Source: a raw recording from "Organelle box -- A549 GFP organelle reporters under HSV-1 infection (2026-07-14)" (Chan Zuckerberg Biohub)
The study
Live A549 human lung adenocarcinoma cells, each well carrying one GFP-tagged organelle marker, are left uninfected or infected with mCherry-tagged herpes simplex virus 1 (HSV-1) at MOI 3 and imaged by spinning-disk confocal every 3 hours.

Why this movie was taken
It is one field of many (32 infected, 18 uninfected with this marker), collected to follow organelles during infection; it was not chosen for what it shows. This is infected well D2. Top left: GFP, labelled EDC4 (P-bodies), but the name is doubtful: the pattern matches ATG101 (autophagosome formation sites) on other plates, so lines may have been swapped. Top right: label-free phase. Bottom left: viral mCherry, which fills infected cells. Bottom right: Hoechst (DNA). GFP is a maximum projection that may not span the whole cell depth; the others are single planes. Six frames, at 0, 3, 6, 9, 12 and 15 h after virus addition; 0.351 µm per pixel. Fluorescence is reduced in size, with fixed contrast and gamma 0.7; the brightest parts may saturate. Bleaching, drift and focus are uncorrected. Cells may move, divide or detach unseen between frames.

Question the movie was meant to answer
Do the GFP pattern, cell shape, nuclei and viral mCherry signal change over 15 h after virus addition, and if so when and in which cells?

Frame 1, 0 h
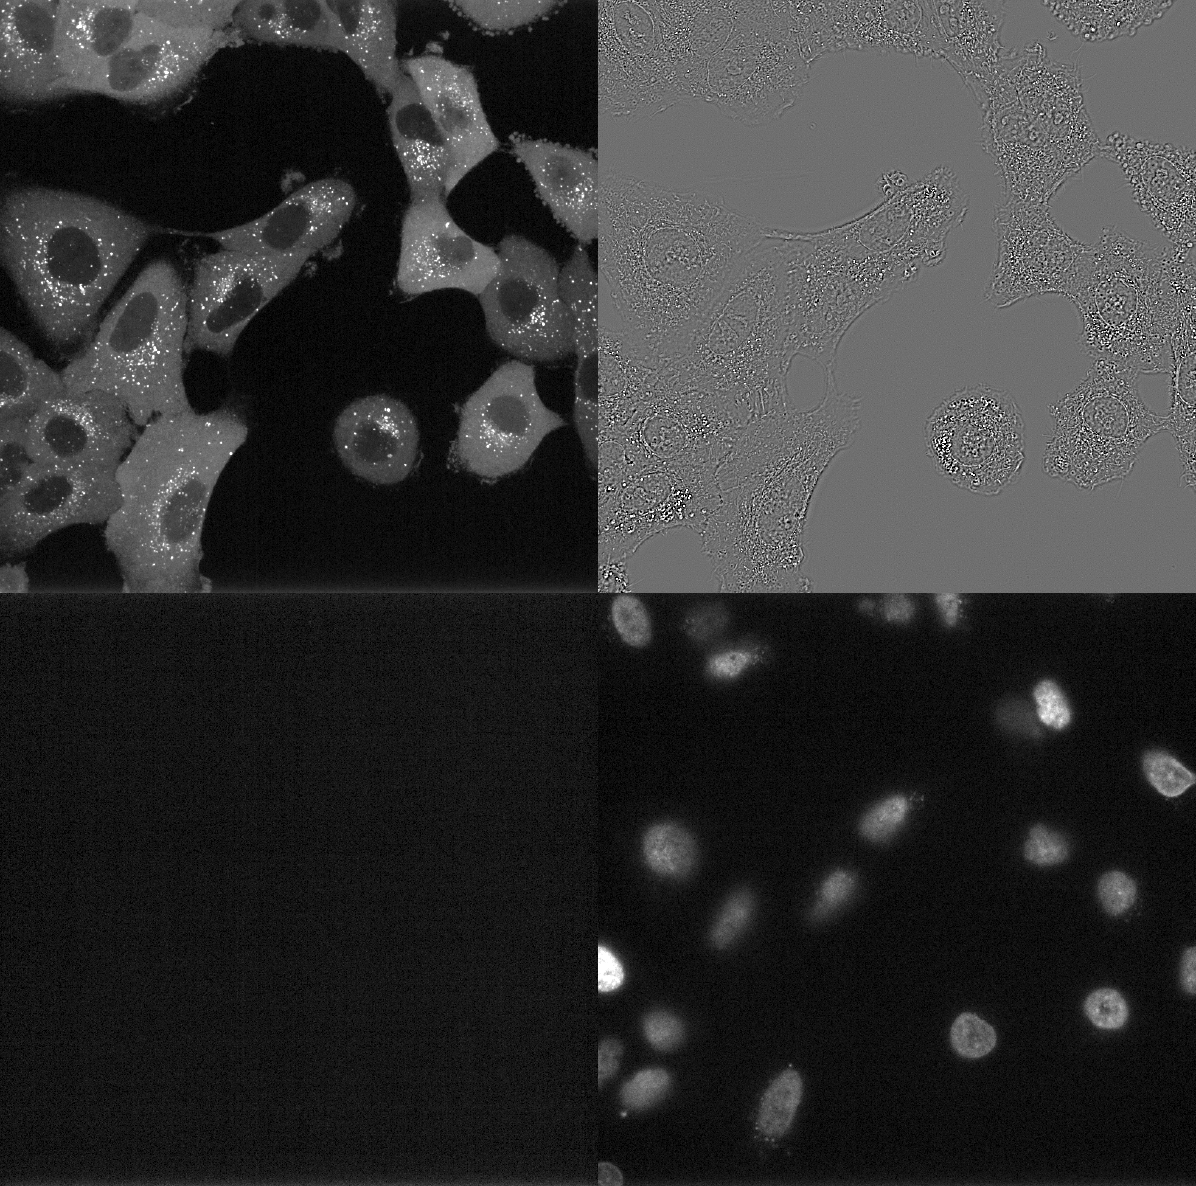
These are A549 lung epithelial cells just as HSV-1 meets them, and they still look uninfected. Viral mCherry is at background everywhere, as expected: incoming capsids must first travel along microtubules to the nuclear pores and release their DNA before viral genes, and enough mCherry to see, can be made. At MOI 3, about 95% of cells should receive at least one infectious particle if the titre holds for this line, though timing should vary from cell to cell.

The GFP-tagged protein sits in two pools, a diffuse cytosolic one largely excluded from nuclei and dozens of bright puncta, often crowded to one side of the nucleus. EDC4 would mark P-bodies, which handle mRNA decapping and decay; ATG101 belongs to the ULK1 complex that starts autophagosomes. So many juxtanuclear puncta resemble membrane compartments more than typical scattered P-bodies, but that cannot settle the identity. HSV-1 targets both pathways: its vhs nuclease degrades mRNA and ICP34.5 blocks Beclin 1.

Most cells are spread and touching neighbours, with smooth oval nuclei. One isolated cell is round but keeps an intact interphase nucleus and its puncta, so it is probably poorly spread rather than in mitosis; its roundness predates any viral effect.

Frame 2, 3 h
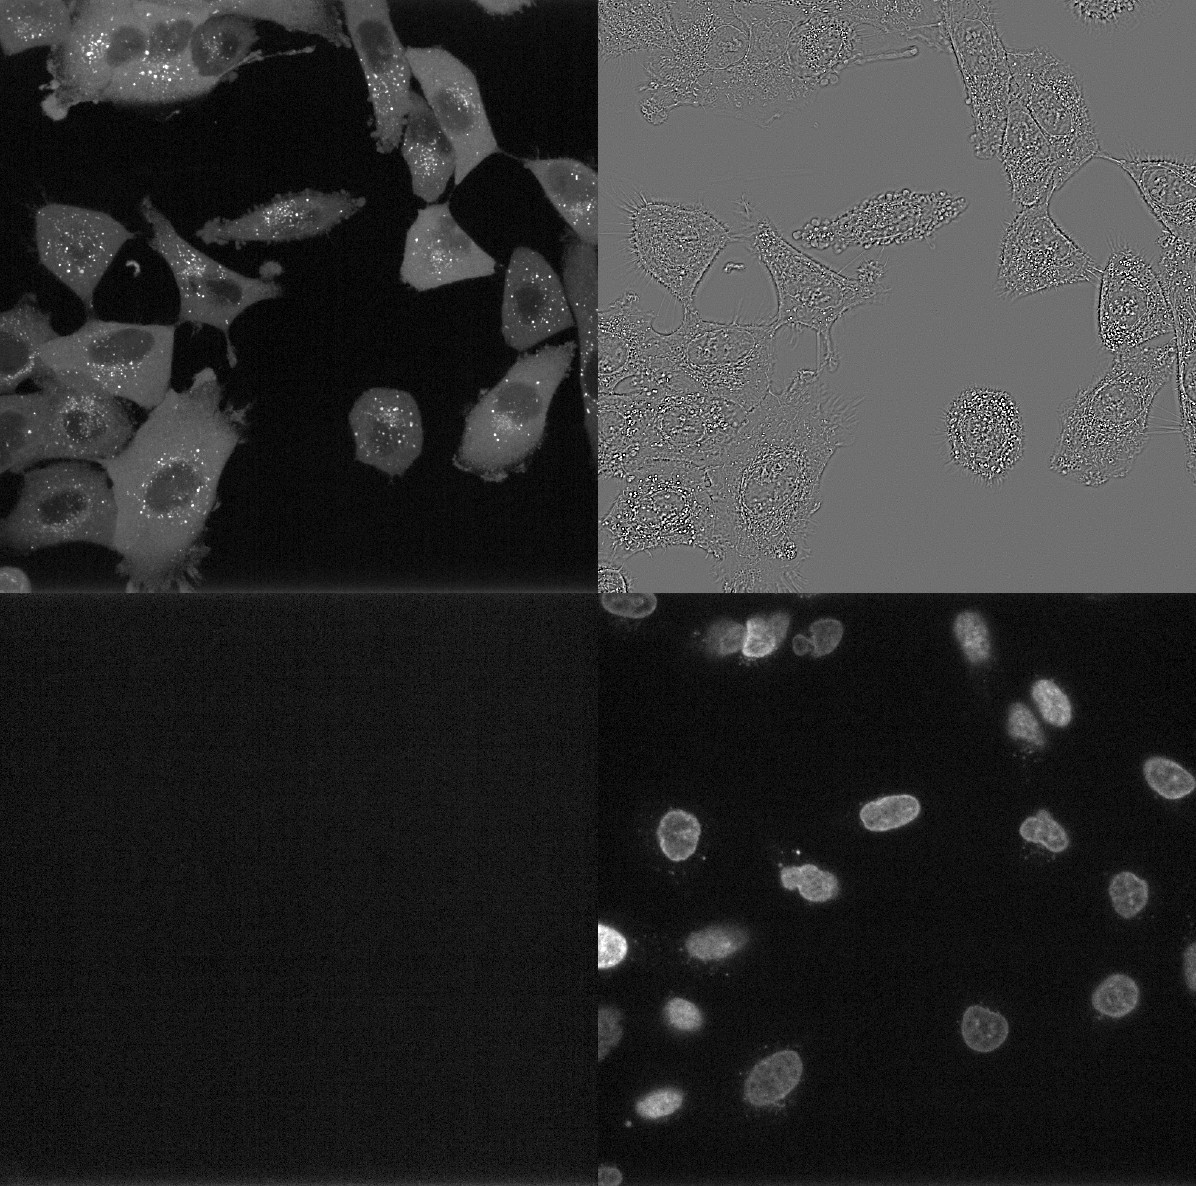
The cells have begun to pull in their edges and loosen from their neighbours, although viral mCherry is still at background. Cell-covered area drops from about 47% to 40% of the field, whereas cells in two uninfected wells spread further over the same 3 h. Contraction therefore probably belongs to infection or to the inoculum, rather than to ordinary migration. An early viral effect on actin and adhesion could precede enough mCherry to see, but nothing here reports that mechanism. The large cell at the left has contracted to a smaller footprint, leaving fine retraction fibres. The touching pair beside it appears to have separated into a spindle-shaped cell with a knobbly surface and an angular cell with thin processes.

The GFP-tagged protein keeps both pools, but puncta look sparser and less crowded beside several nuclei. Puncta thin at least as much in uninfected wells over this interval, so the loss is not evidence of a viral attack; bleaching and the depth sampled are likelier. Nuclei stay intact. Some look lobed, as some uninfected ones do, and their sharper rims probably reflect better focus rather than viral chromatin remodelling, which usually becomes visible later.

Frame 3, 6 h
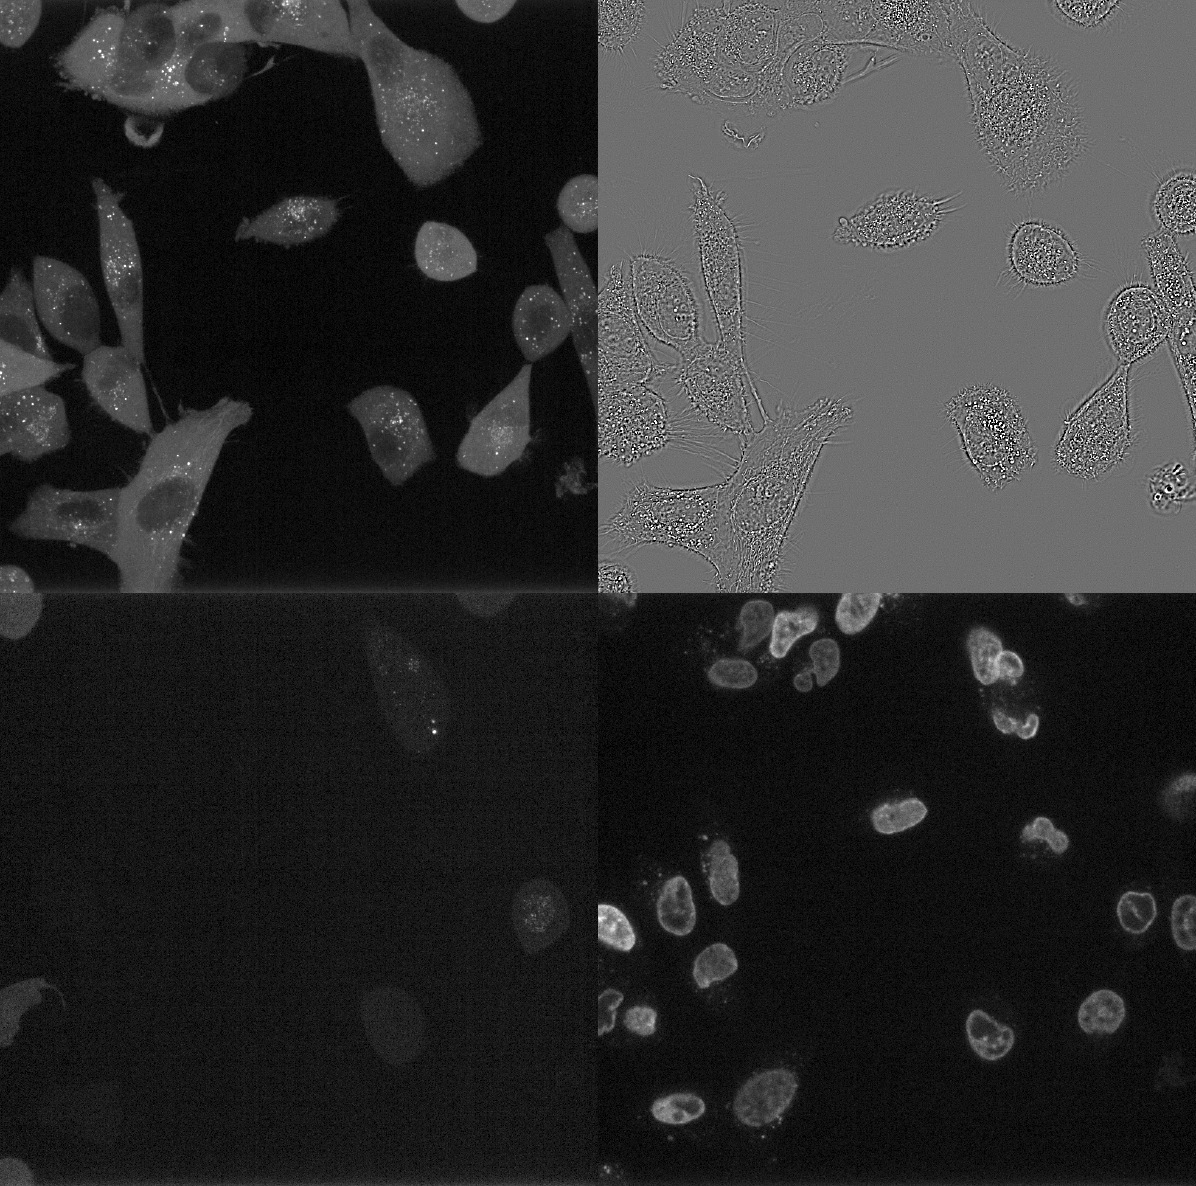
Viral gene expression has now reached detectable levels in a minority of cells, covering about 16% of the cell area. mCherry is faint and diffuse in several, including the formerly round isolated cell, while the cell with the brightest diffuse GFP stays negative, which argues against bleed-through. One rounded cell at the right edge also has grainy mCherry over its nucleus, possibly viral protein gathering at replication or assembly sites. Its DNA, evenly textured at 3 h, now forms a rim with an internal strand. The isolated cell's nucleus has become indented and rimmed too, as expected if viral replication compartments push host chromatin outward.

Three bordered neighbours near the top have apparently merged. One large, weakly mCherry-positive cell now holds all three nuclei, with no border between them in GFP or phase. The diffuse GFP, two- to threefold brighter in one partner at 3 h, is now nearly even, as expected if their cytoplasm has mixed. Fusion by viral glycoproteins is the likely cause, though wild-type HSV-1 usually fuses cells only to a limited extent (PMC2453120). Two of its nuclei already carry mCherry, as a fine cluster in one and two bright foci in another.

Contraction and rounding continue in mCherry-negative cells as well, so shape does not follow the reporter. Puncta persist in positive cells, yet they thin markedly around the nucleus of the large, negative lower-left cell; loss of puncta therefore does not track mCherry either.

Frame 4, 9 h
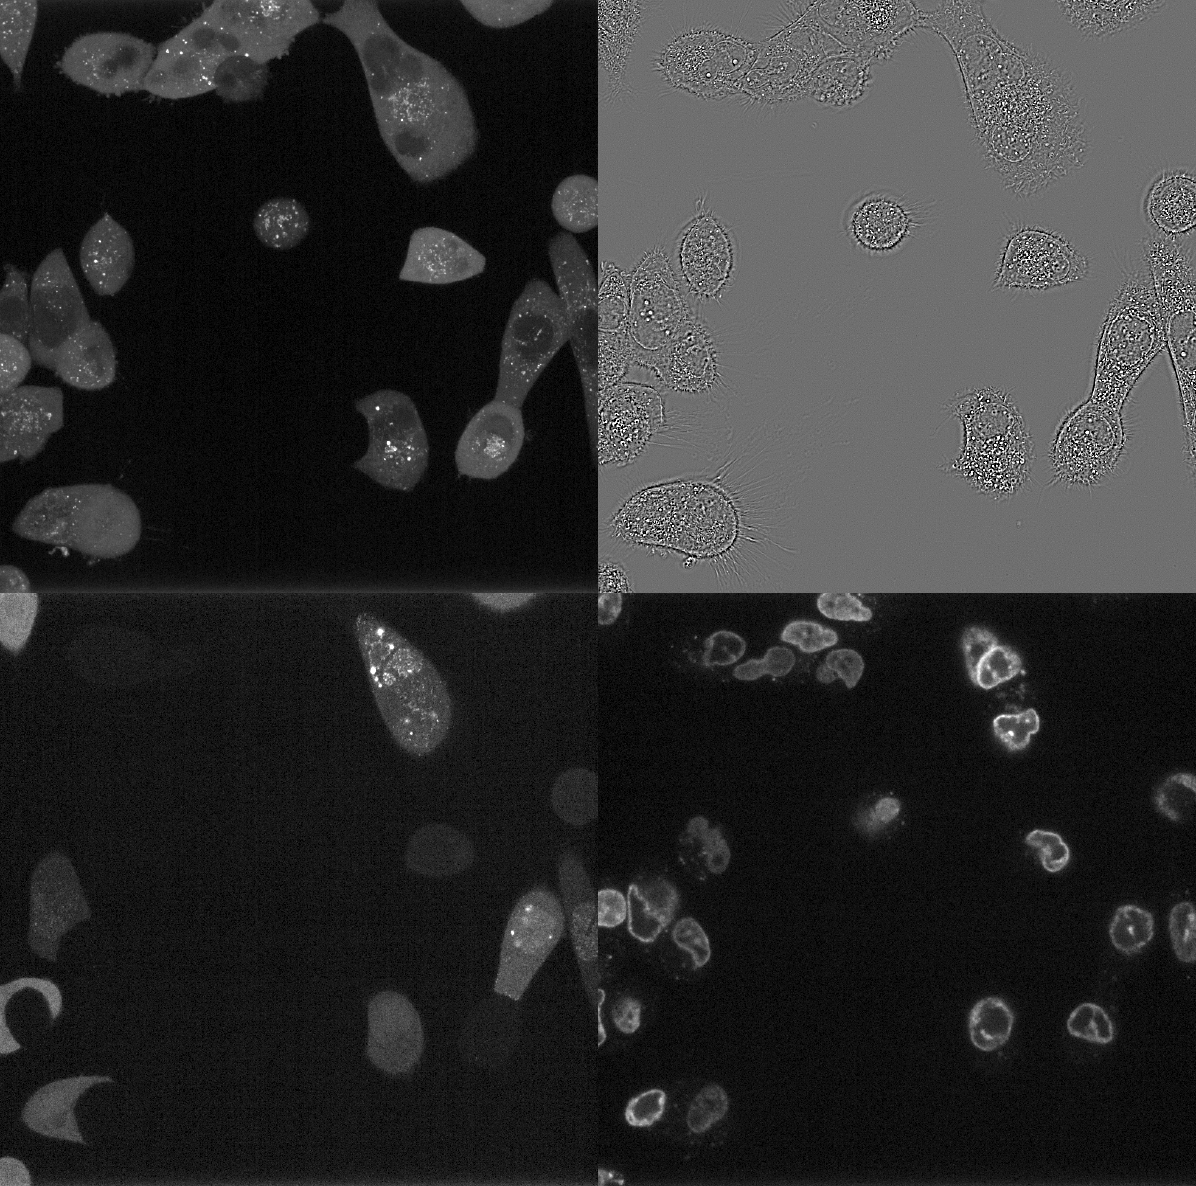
Viral gene expression has now spread and risen sharply, from about 16% to 49% of the cell area. mCherry is brighter in the cells positive at 6 h and newly visible in several others, weakly even in the cell with the brightest GFP. In the large upper cell it forms grainy patches and bright foci over nuclei. In the right-edge cell the earlier grains have become a few large nuclear foci, probably enlarging or merging replication or assembly sites. More nuclei show DNA pushed into rims and strands, including one lower-right cell whose mCherry is barely detectable, so chromatin remodelling can precede a clear reporter signal.

Shape still does not track mCherry: the large lower-left cell collapses into a ball with retraction fibres while negative, against a positive neighbour with a sharp border, whereas the right-edge positive cell re-elongates. GFP puncta persist in most positive cells and look fewer but larger in the isolated one, perhaps by clustering.

The large upper cell still has one borderless cytoplasm around its three nuclei, now clearly seen, which supports fusion over passing overlap. A separate group to its left still shows borders: a faintly mCherry-positive cell abuts a broader, even fainter neighbour across a distinct line.

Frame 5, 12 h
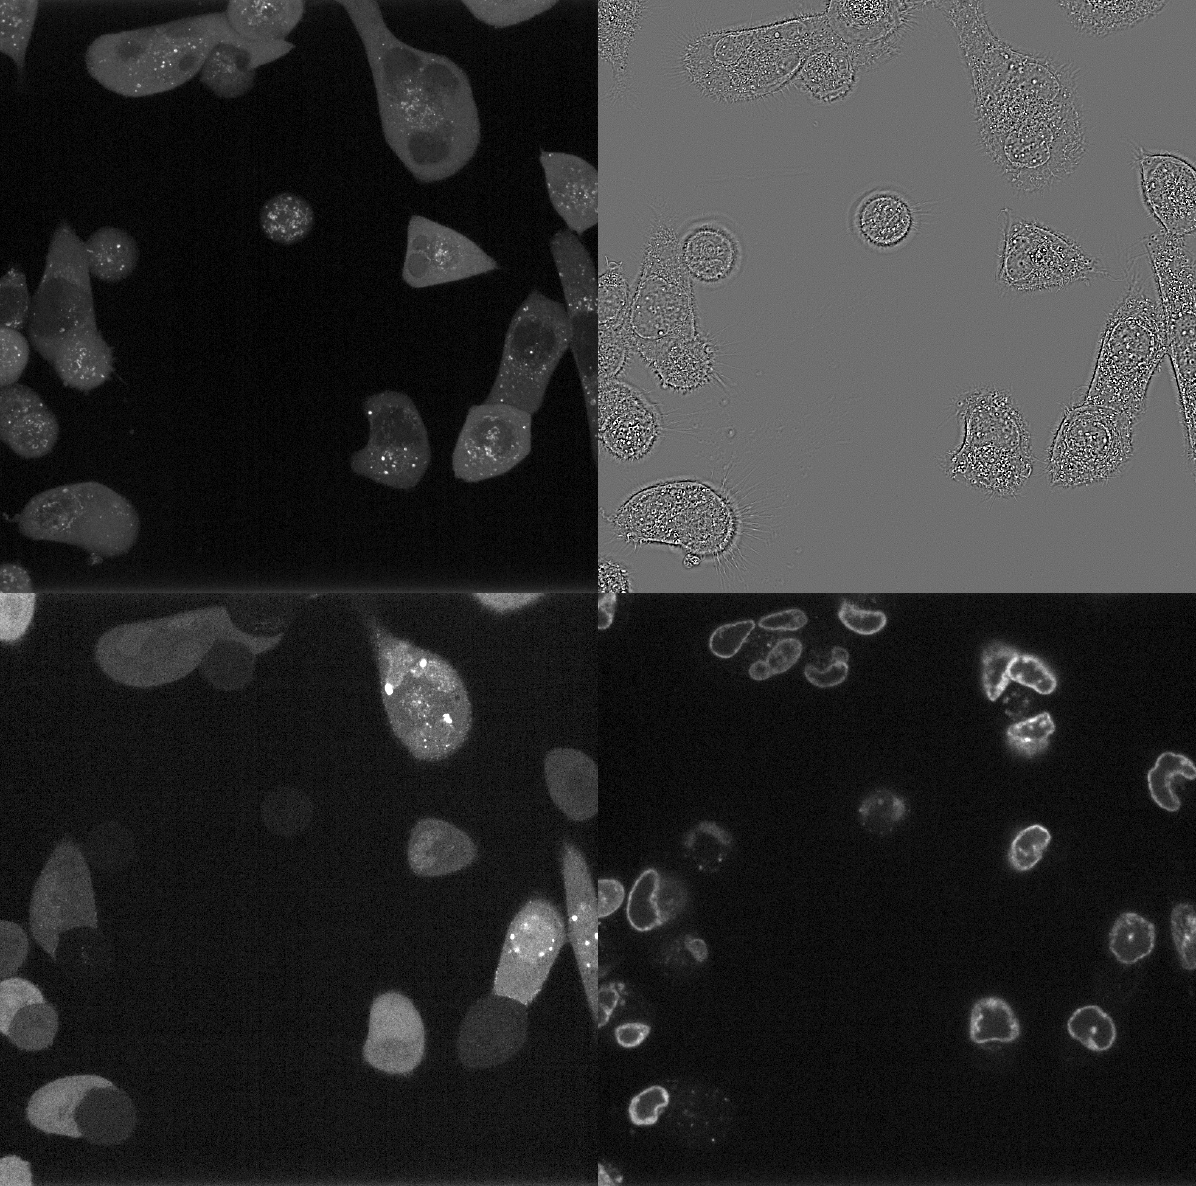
Infection has now become nearly general, with mCherry over about 85% of the cell area. mCherry rises in established cells and appears faintly in the central round cell, the newly rounded left spindle cell and the lower-left ball, so that ball's earlier lack of signal reflected delayed expression rather than escape. Onset differing by more than 3 h between cells is usual in HSV-1 infection (PMC5671993). Several weakly positive cells are round while brighter ones stay spread, again separating shape from reporter level.

The two left members of the upper-left group now share continuous GFP and even mCherry without their 9 h boundary, around about three nuclear profiles. This suggests a second fusion, although overlap remains possible, and their GFP was already similar, so mixing cannot be judged from it. Adjoining dim cells keep sharp borders.

Upper-left nuclei shift from textured to rimmed DNA, consistent with replication compartments displacing chromatin. Nuclear mCherry foci multiply in the right-hand cells, mostly at the nuclear rim, while the large upper cell has a few larger bodies at the margins of its nuclei, perhaps viral protein aggregates or assembly sites.

GFP puncta persist in most cells, arguing against wholesale loss. Faint DNA in rounded cells may simply be out of plane.

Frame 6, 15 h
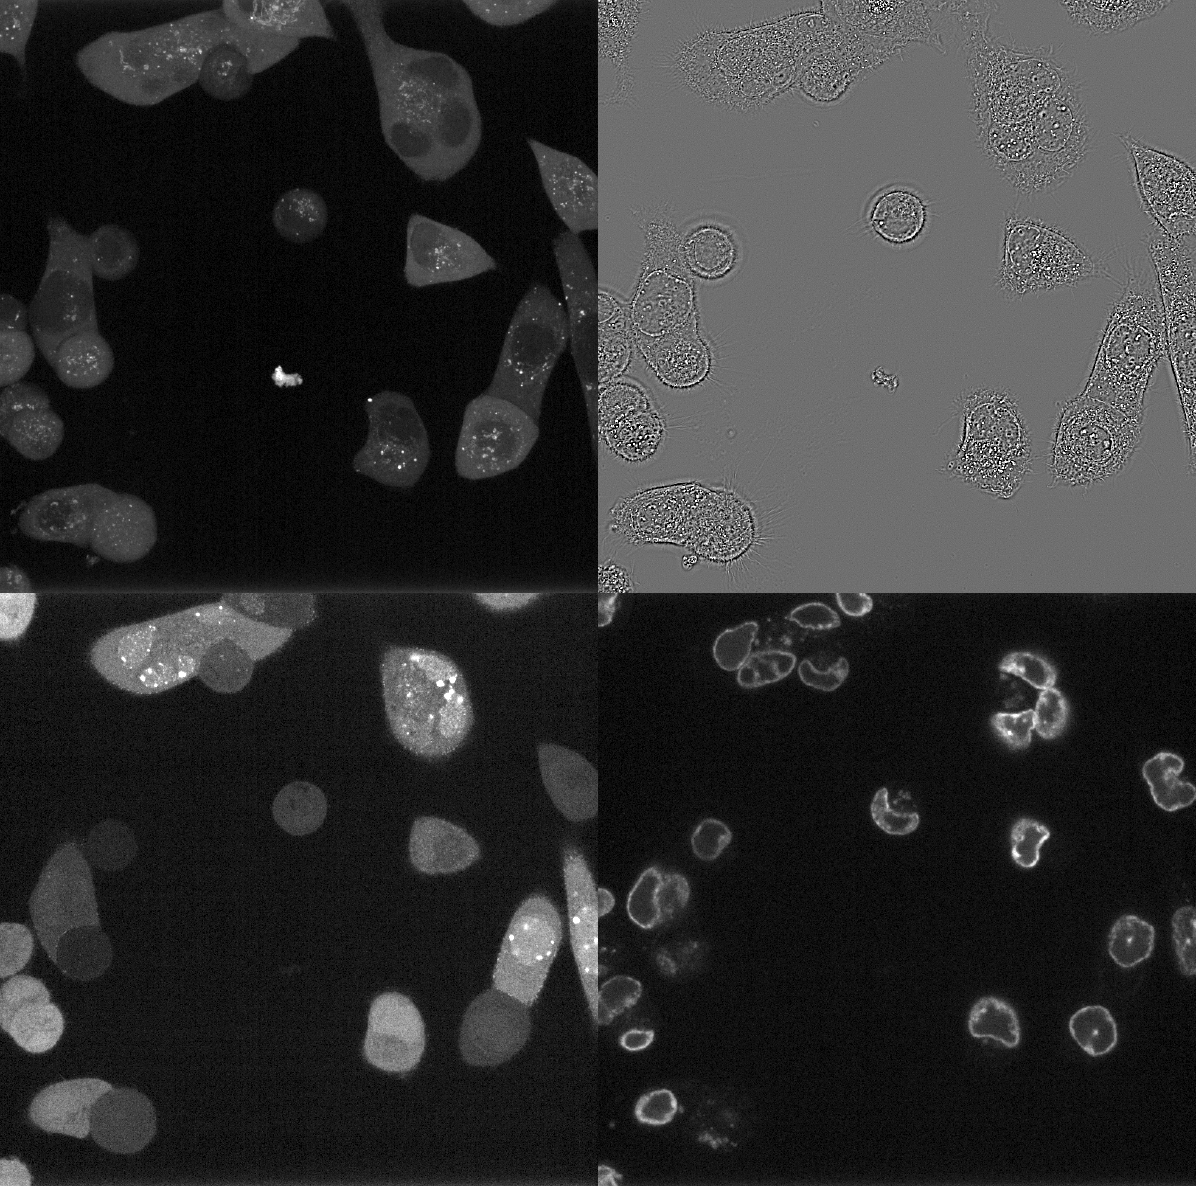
Viral gene expression has advanced most abruptly in the joined upper-left cells. Their mCherry, low and diffuse at 12 h, rises sharply, and all three nuclear profiles acquire foci together, two of them also turning grainy. Such synchrony within uninterrupted cytoplasm strengthens the case for fusion, with viral products probably shared, while the adjoining dim cells stay separate. Nuclear mCherry probably marks replication or assembly sites. In the large upper cell, nuclei regroup and bright bodies gather between them.

The central round cell now has modestly stronger mCherry and a clear crescent of DNA, consistent with chromatin pushed aside, though better focus may help. The lower-left ball also brightens, while several weakly positive cells change little, so infection remains asynchronous.

Rounding is reversible: the weakly positive cell at the top edge spreads again. In that cell the GFP-tagged protein now forms long bright threads among its puncta, and one short thread appears in the joined cell, so the protein may be lining tubules or fibres. Puncta gather to one side in the central cell but persist in most others. Over 15 h, viral expression and nuclear remodelling progress more consistently than any GFP change. Cells now cover less than half their starting area, whereas uninfected cells spread and divided, so contraction goes with infection even though it does not follow mCherry cell by cell.

